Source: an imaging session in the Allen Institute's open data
# Visual cortex when the picture goes away: cells for a shut eye and cells for a blank screen

Every so often, the mouse in this session shut its eye for about half a second, perhaps to wipe its face. Almost every time, a scattered group of neurons in its visual cortex burst into activity and stayed active until the eye reopened. Most of them answered the closing eye far more strongly than any grating on the screen, and they were commonest at the greatest depth recorded.

Nearer the surface, a different and much larger population became active when the eye stayed open but the screen went grey. While the mouse rested, these cells outnumbered those excited by the grating that it saw most often. They also supplied most of what looks like a response to a missing stimulus. In this cortex, a blank screen and a shut eye each had their own active cells.

## The circuit and the experiment

Primary visual cortex (V1) receives the eye's signals through the thalamus. It passes them to higher areas, including its neighbour, the lateromedial area (LM). Cells in both areas prefer particular orientations and directions of motion. One theory holds that they also compare their input with a prediction and signal the difference. The Allen Institute's OpenScope experiment tests this by establishing a regular pattern and occasionally breaking it.

The animal was a 108-day-old male, head-fixed on a running disc, with no task or reward. Its neurons, excitatory and inhibitory alike, made the calcium indicator jGCaMP8s in a form confined to the cell body. Two-photon imaging followed 1,637 cell bodies for 73 minutes, about eleven times a second, at four depths in each area. The planes near 50 µm lie in layer 1, those near 200 and 300 µm span layers 2/3 and perhaps upper layer 4, and those near 400 µm lie around the border of layers 4 and 5. These assignments rest on depth alone.

In the 27-minute oddball block, one drifting grating, the standard, appeared for 0.37 s every 0.7 s. About 6% of the time it was turned by 45° or 90°, shown motionless, or omitted. Mixed blocks before and afterwards showed 14 directions, the motionless grating and blanks equally often. Later came a rapid mixed block, the standard at irregular intervals, a continuously visible grating, a film shown twice, and small patches for mapping receptive fields.

The ordinary responses were in place. Direction signals appeared within about 0.1 s of a grating's onset. Cells distinguished among directions in 66% of cases at 200–300 µm, 34% at 400 µm and 17% in layer 1, although weaker signals in the deepest and shallowest planes probably contribute to that gap. The film reliably drove 68% of all cells.

All measurements below come from this one session. Activity is often given in standard deviations (SD) of a cell's own signal, and bracketed ranges are 95% confidence intervals across trials.

## 1. A small population, commonest at depth, fires when the eye shuts

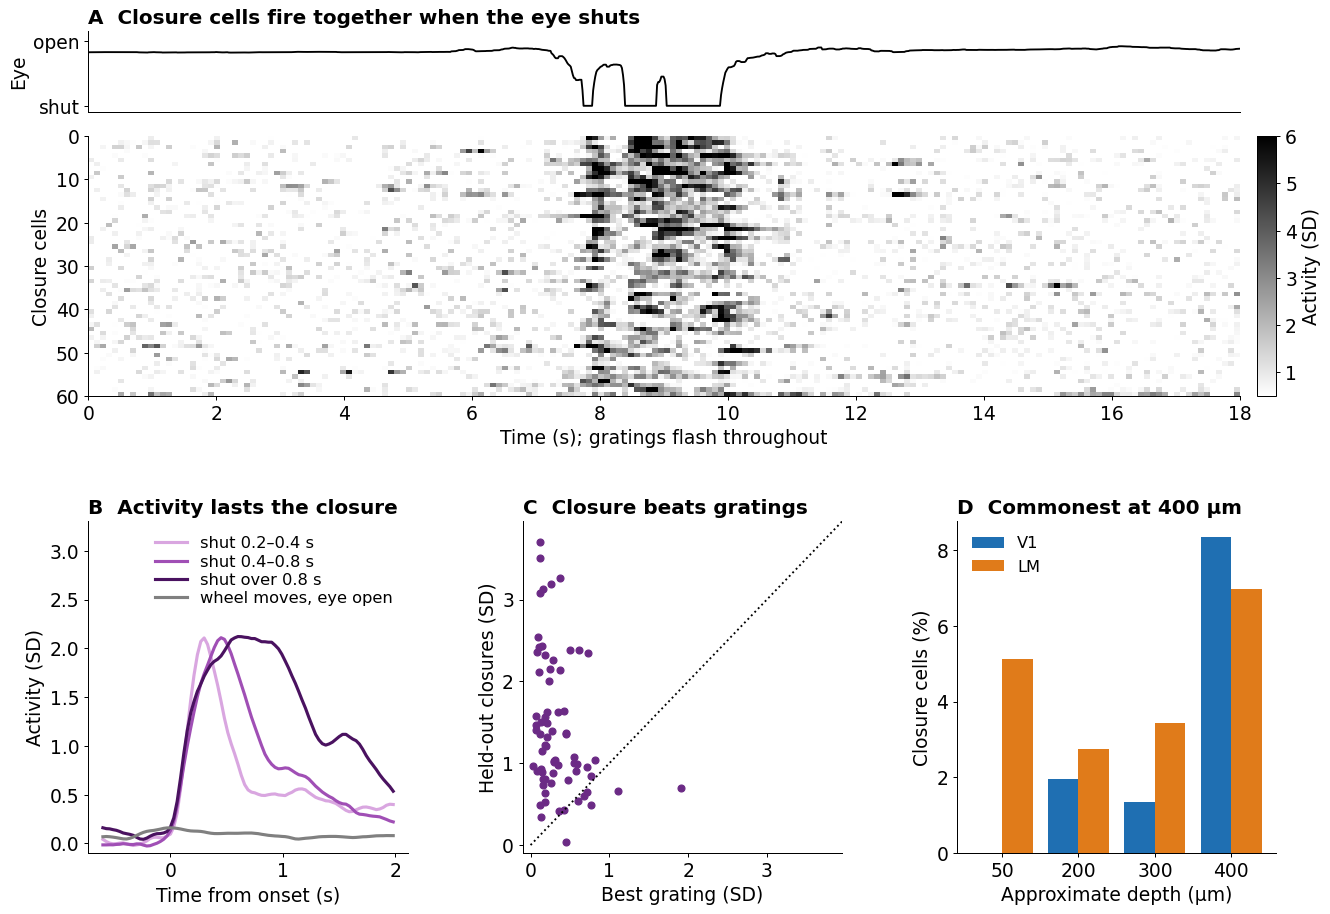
The eye narrowed and vanished from the tracking camera 100 times, often in clusters, for a median of 0.57 s. These closures raised activity in 16% of cells and lowered it in 20%. Sixty cells, called closure cells here, stood out by rising more than one SD (panel A). They reached half their peak 0.14 s after the closure began and remained active through closures lasting a second (panel B). They fell back to half about 0.2 s after the eye reopened.

Closure cells made up 7.5% of the population at 400 µm, against 2.3% at 200–300 µm. The deep bias held in V1 and LM separately (panel D). Layer 1 contributed two of its 99 cells.

Their behaviour was very dependable. Of 70 cells picked out by the first 43 closures alone, 97% responded again to the remaining 57. Their median response to those later closures was 1.2 SD, against 0.25 SD for their best grating (panel C). As a group they signalled 56 of the 57, and all 45 of their largest joint bursts in that period coincided with a blink or closure.

The closures were more than simple blinks. Nearly all came with some body movement. About half interrupted a run, and the mouse then all but stopped, slowing from a median of 38 cm/s to under 2, as it might to wipe its face with a paw.

Movement, or a jolt of the brain, nevertheless explains the response poorly. Closure cells averaged about 1.8 SD during full closures and 0.5 SD during partial ones, but only 0.1 SD when the wheel started moving with the eye open and 0.2 SD after rapid eye movements. They ignored 141 abrupt stops made with the eye open, and responded equally to closures that began from running or from rest. The surrounding tissue brightened by only 3% as much as the cells. A shift of focus should also dim some cells as much as it brightens others, yet the largest fall was 0.7 SD and the largest rise 3.6 SD.

The simplest guess is a response to darkness. A closing lid, or a paw over it, dims the whole retina, which should drive the pathways that signal light decrements, whereas gratings leave average brightness roughly unchanged. The timing fits, since the cells followed the lid and did not anticipate it. But the screen never went dark, so touch or a copy of the motor command remains possible. In monkeys, a minority of visual cortical neurons do distinguish blinks from external darkening (reviewed in PMC10466800). Nor did the closures block vision entirely: responses to the standard were on average only halved.

## 2. At rest, a quarter of the cells prefer grey to the standard grating

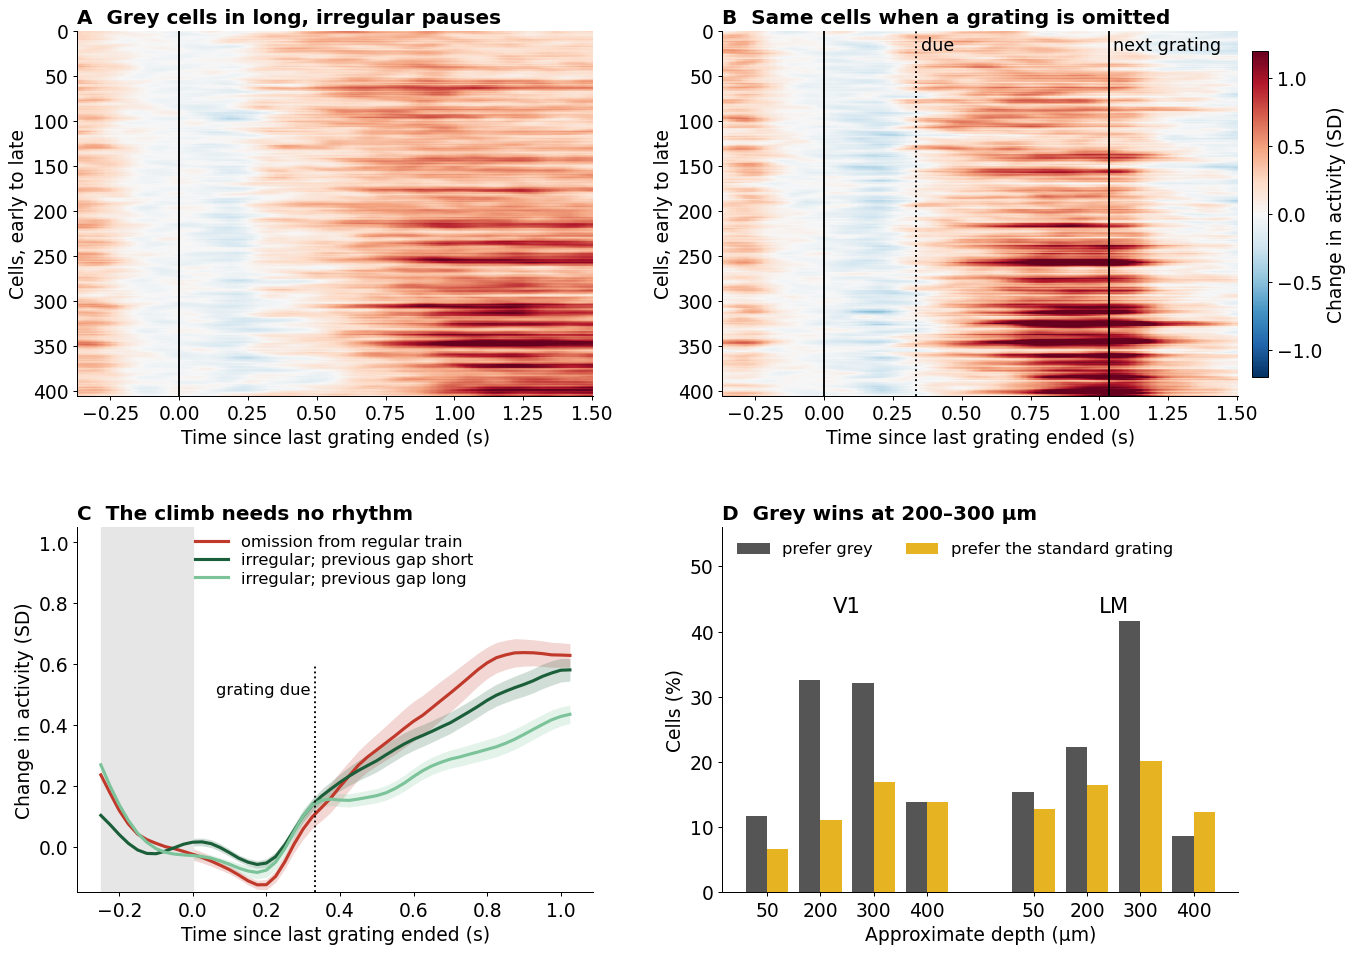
When the standard came at irregular intervals, 406 cells (25%) were more active late in a one-second pause than during the grating. Only 237 (14%) showed the reverse. These grey cells were a feature of the upper layers. At 200–300 µm they outnumbered grating-driven cells two to one, 31% against 16%, while at 400 µm the groups were about equal, 11% against 13% (panel D).

That excess belonged to the resting mouse, which hardly ran in this block. During running in the mixed blocks the balance reversed, with 14% of cells preferring the standard and 9% a blank. With all directions and both states pooled, gratings excited 23% of cells and suppressed 14%.

The grey cells' recovery followed a set course. About 0.2 s after a grating ended, the driven cells were fading and the grey cells had not yet started, so the average signal of the whole population dipped to about half its usual level. The grey cells then came on at staggered times (panel A). Most reached half their eventual activity between 0.3 and 0.9 s after the grating, and their order was moderately repeatable between separate sets of pauses (rank correlation 0.46).

Most grey cells were ordinary visual neurons being shown the wrong thing. The film reliably drove 81% of them, and 58% were tuned for direction. Among tuned cells, 39% of those preferring the orientation at right angles to the standard were grey cells, against 18% of those preferring the standard's own orientation. The two oblique orientations differed about as much, however, so distance from the standard is not the whole rule.

Grey cells were also largely separate from closure cells. Eight cells belonged to both groups, near the dozen expected by chance, and the typical grey cell barely changed when the eye shut. A loss of pattern is therefore not enough to explain the closure response, and shutting the eye does not reproduce the effect of a grey screen.

The probable mechanism is broad inhibition. A large, high-contrast grating excites the cells that match it and recruits interneurons that hold down many others. When it ends, those others recover at their own rates, or overshoot; the screen was never grey for long enough to tell which. Inhibition itself was not measured here, and a withdrawal of excitation could look the same.

## 3. The response to an omission is mostly that same recovery

Leaving out one standard lengthened the grey interval from a third of a second to about one second. Late in that gap, the average signal across all cells was 1.5 times its level during the standard itself. Taken alone, this looks like a cortex announcing a failed prediction.

The cells involved suggest something simpler. Of 203 cells that rose clearly during omissions, 80% were grey cells already defined by irregular pauses, where no exact arrival time could be predicted (panel B above). Only eight showed no rise at all in those pauses. Across the population, the patterns in the two situations correlated at 0.73. The climb was under way before the missing grating was due (panel C). It was also present, though at less than half the size, in 13 of 14 blanks that the resting mouse saw in the opening mixed block, before the day's long run of standards.

The size of the climb goes against a complete explanation. For cells chosen even-handedly from both situations, it was 1.6 times larger during omissions than during irregular pauses (1.3–1.9). Recent stimulation accounts for part of this. Within the irregular block, the climb was about 1.5 times larger (1.2 times in firing inferred from the calcium signal) when the previous two gratings had come close together, as they did in the regular train. Against those better-matched pauses, the omission's advantage shrank to 1.3 times (1.1–1.6). The cells in the figure were chosen from irregular pauses, so it understates the difference somewhat.

A rebound that grows with the amount of preceding suppression would produce this pattern. The remainder could reflect expectation, a longer history of stimulation, or the later timing of the irregular block. Other work points the same way. Spiking in mouse visual cortex ramps through an omitted image without interruption (PMC12094227), and ramps in visual and parietal cortex are nearly identical under regular and irregular timing (PMC13496207). The modest excess seen here departs from that second result.

## 4. A right-angle turn amplifies the cells already tuned to it

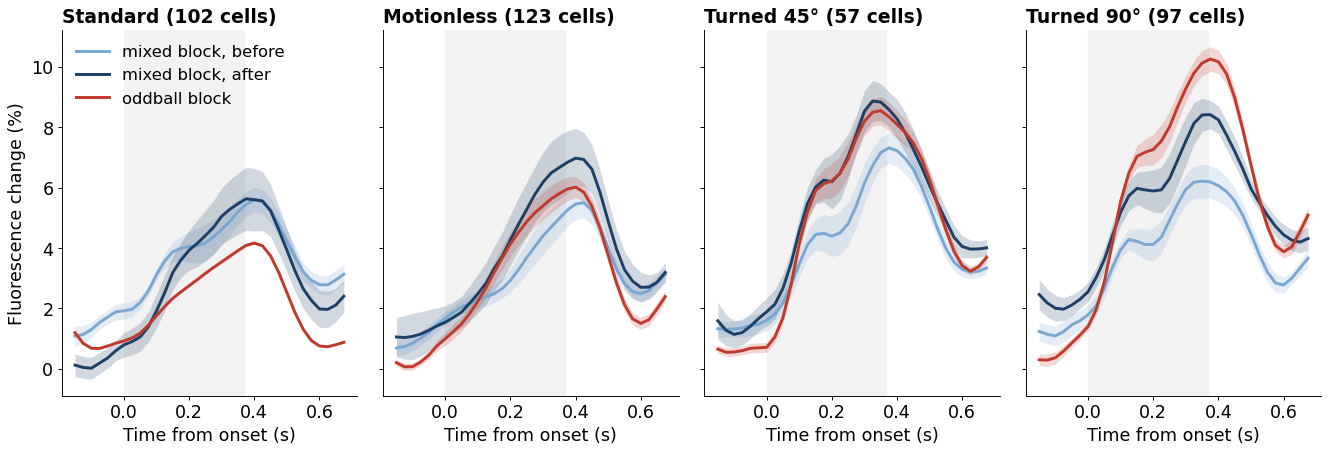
The figure follows the cells that favour each grating, on trials when the mouse was still; the grey band marks the stimulus. Repetition reduced activity during the standard to 0.71 of its level in the mixed blocks (0.61–0.83). Among the oddballs, only the right-angle turn clearly gained. The motionless grating evoked 1.05 times its mixed-block level (0.85–1.30), the 45° turn 1.12 times (0.97–1.31), and the 90° turn 1.40 times (1.22–1.62).

Only the 90° oddball exceeded both the earlier and the later mixed block, by factors of 1.6 and 1.2. Cells also started from a lower baseline in the oddball block. Measured from that baseline, the three ratios rose to 1.30, 1.35 and 1.84.

The gain was specific. The remaining cells were no more active during the 90° grating than in the mixed blocks, so the whole population's fluorescence stayed level (0.95 times), although its inferred firing rose 1.3-fold. The pupil did not widen afterwards. Nor did the gain grow up the hierarchy: it was about 1.55 in V1 and 1.30 in LM.

Adaptation could explain this pattern. Each oddball was four times rarer than the same grating in the mixed blocks. Cells tuned to 90° probably share the least input with the standard, and they rested a median of 27 s between oddballs. Inhibition from cells tuned to the standard may also have weakened. Against a simple account based on rest, a few seconds without a similar grating made little difference in the mixed blocks. Those blocks offered almost no rests as long as 27 s, however, so slow recovery and true deviance detection cannot be separated.

## 5. Running amplifies upper V1 most, and quiets many LM cells

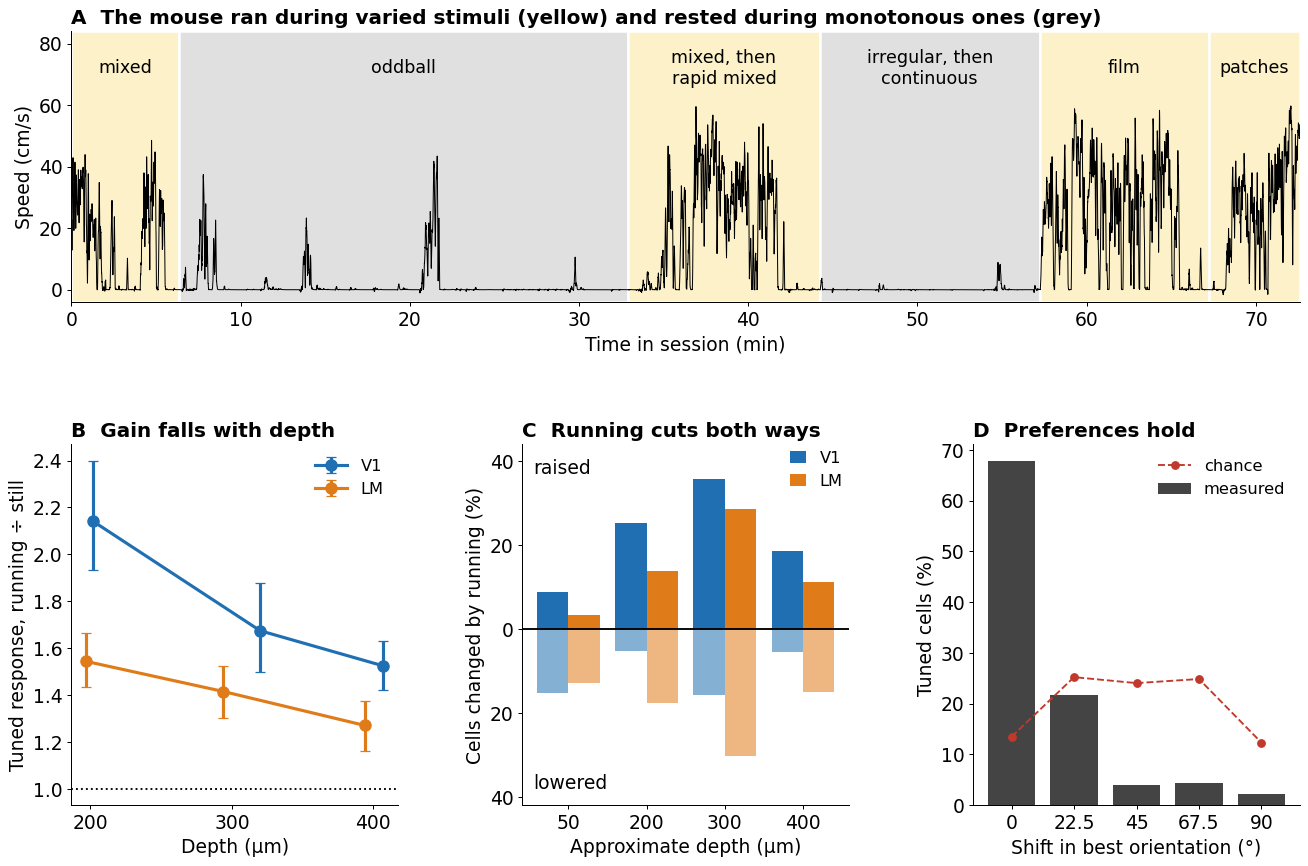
This mouse's behaviour tracked the programme (panel A). It ran for 46–70% of the time in each of the five varied blocks, and for only 2–9% in the three dominated by a single orientation. With so few transitions, that may be partly coincidence. It matters nonetheless, because an ordinary stimulus was usually seen by a running animal and an oddball by a resting one. With running and resting trials pooled, the 90° oddball's gain shrank from 1.4 to 1.2.

Within the mixed blocks, running enlarged the difference between a tuned cell's preferred and orthogonal responses by a factor of 1.6. Of 658 tuned cells, 76% moved in that direction. Activity during orthogonal gratings barely changed, so running acted as a multiplier. The factor was 2.1 at 200 µm in V1 and fell to 1.5 at 400 µm. In LM it went from 1.5 to 1.3, a less certain trend (panel B).

Individual cells disagreed about the sign of the change in their overall activity (panel C). In V1, running raised 26% of cells and lowered 9%. In LM it raised 16% and lowered 20%, and at 300 µm it lowered 30% and raised about as many. Each cell tended to repeat its behaviour in the two mixed blocks (correlation about 0.7). Brain movement can mimic such suppression, and it appeared twice as often at the edges of the images. Those edge cells are excluded here, but the suppressed fractions remain less secure than the multiplier.

A wider pupil alone did not reproduce the effect. In the still mouse, cells tuned to the standard responded no more strongly when the pupil was a third wider, whereas running nearly doubled their activity. Running did bring a wider pupil still, so very high arousal is not excluded.

Running is often thought to amplify responses by recruiting VIP interneurons, which inhibit other inhibitory cells. That account is incomplete, because all three major interneuron classes can increase their activity during running with visual stimulation (PMC5030095). A guess consistent with this session is that the balance favours amplification in upper V1 and tips further towards inhibition in LM.

## 6. Preferences hold while responses grow

More than 2,000 repetitions of one grating did little to rearrange what cells preferred. Of 564 cells tuned in the first mixed block, 89% had a best orientation within 22.5° of the original 33 minutes later, where chance would give 39% (panel D above). Their tuning curves correlated at a median of 0.85 between these identically ordered blocks, and at about 0.8 with the differently ordered rapid block. On equal numbers of trials, agreement across the half hour was only slightly worse than agreement within a block, 0.59 against 0.65. Most apparent changes of preference were therefore trial-to-trial noise, with a small real drift on top.

Response size changed more, and in an unexpected direction. Tuned responses were 35% larger in the second mixed block when the mouse was still, and 24% larger when it ran. Even the response to the standard, although depressed relative to the mixed blocks, grew by 38% between the first and last five minutes of the oddball block. Repetition thus imposed its cost early and did not go on wearing the response down.

Because the growth also appeared for gratings that had not been repeated, it is unlikely to be learning about the standard. A slow change in excitability or in the optical signal is more plausible; the imaging planes drifted by 4–8 µm over the session. Stable preferences with changeable strength are what one would expect if a cell's connections fix what it responds to, while state and recent history set how much.

## What remains open

In this mouse, the cells that responded to a broken pattern were largely identifiable without one. Grey cells filled the omissions, and orientation-tuned cells carried the right-angle oddball, each with a moderate extra gain that may or may not involve prediction. The closure cells are the least explained. Briefly darkening the screen with the eye open would show whether they report darkness itself or the animal's own act of closing, and perhaps wiping, its eye.

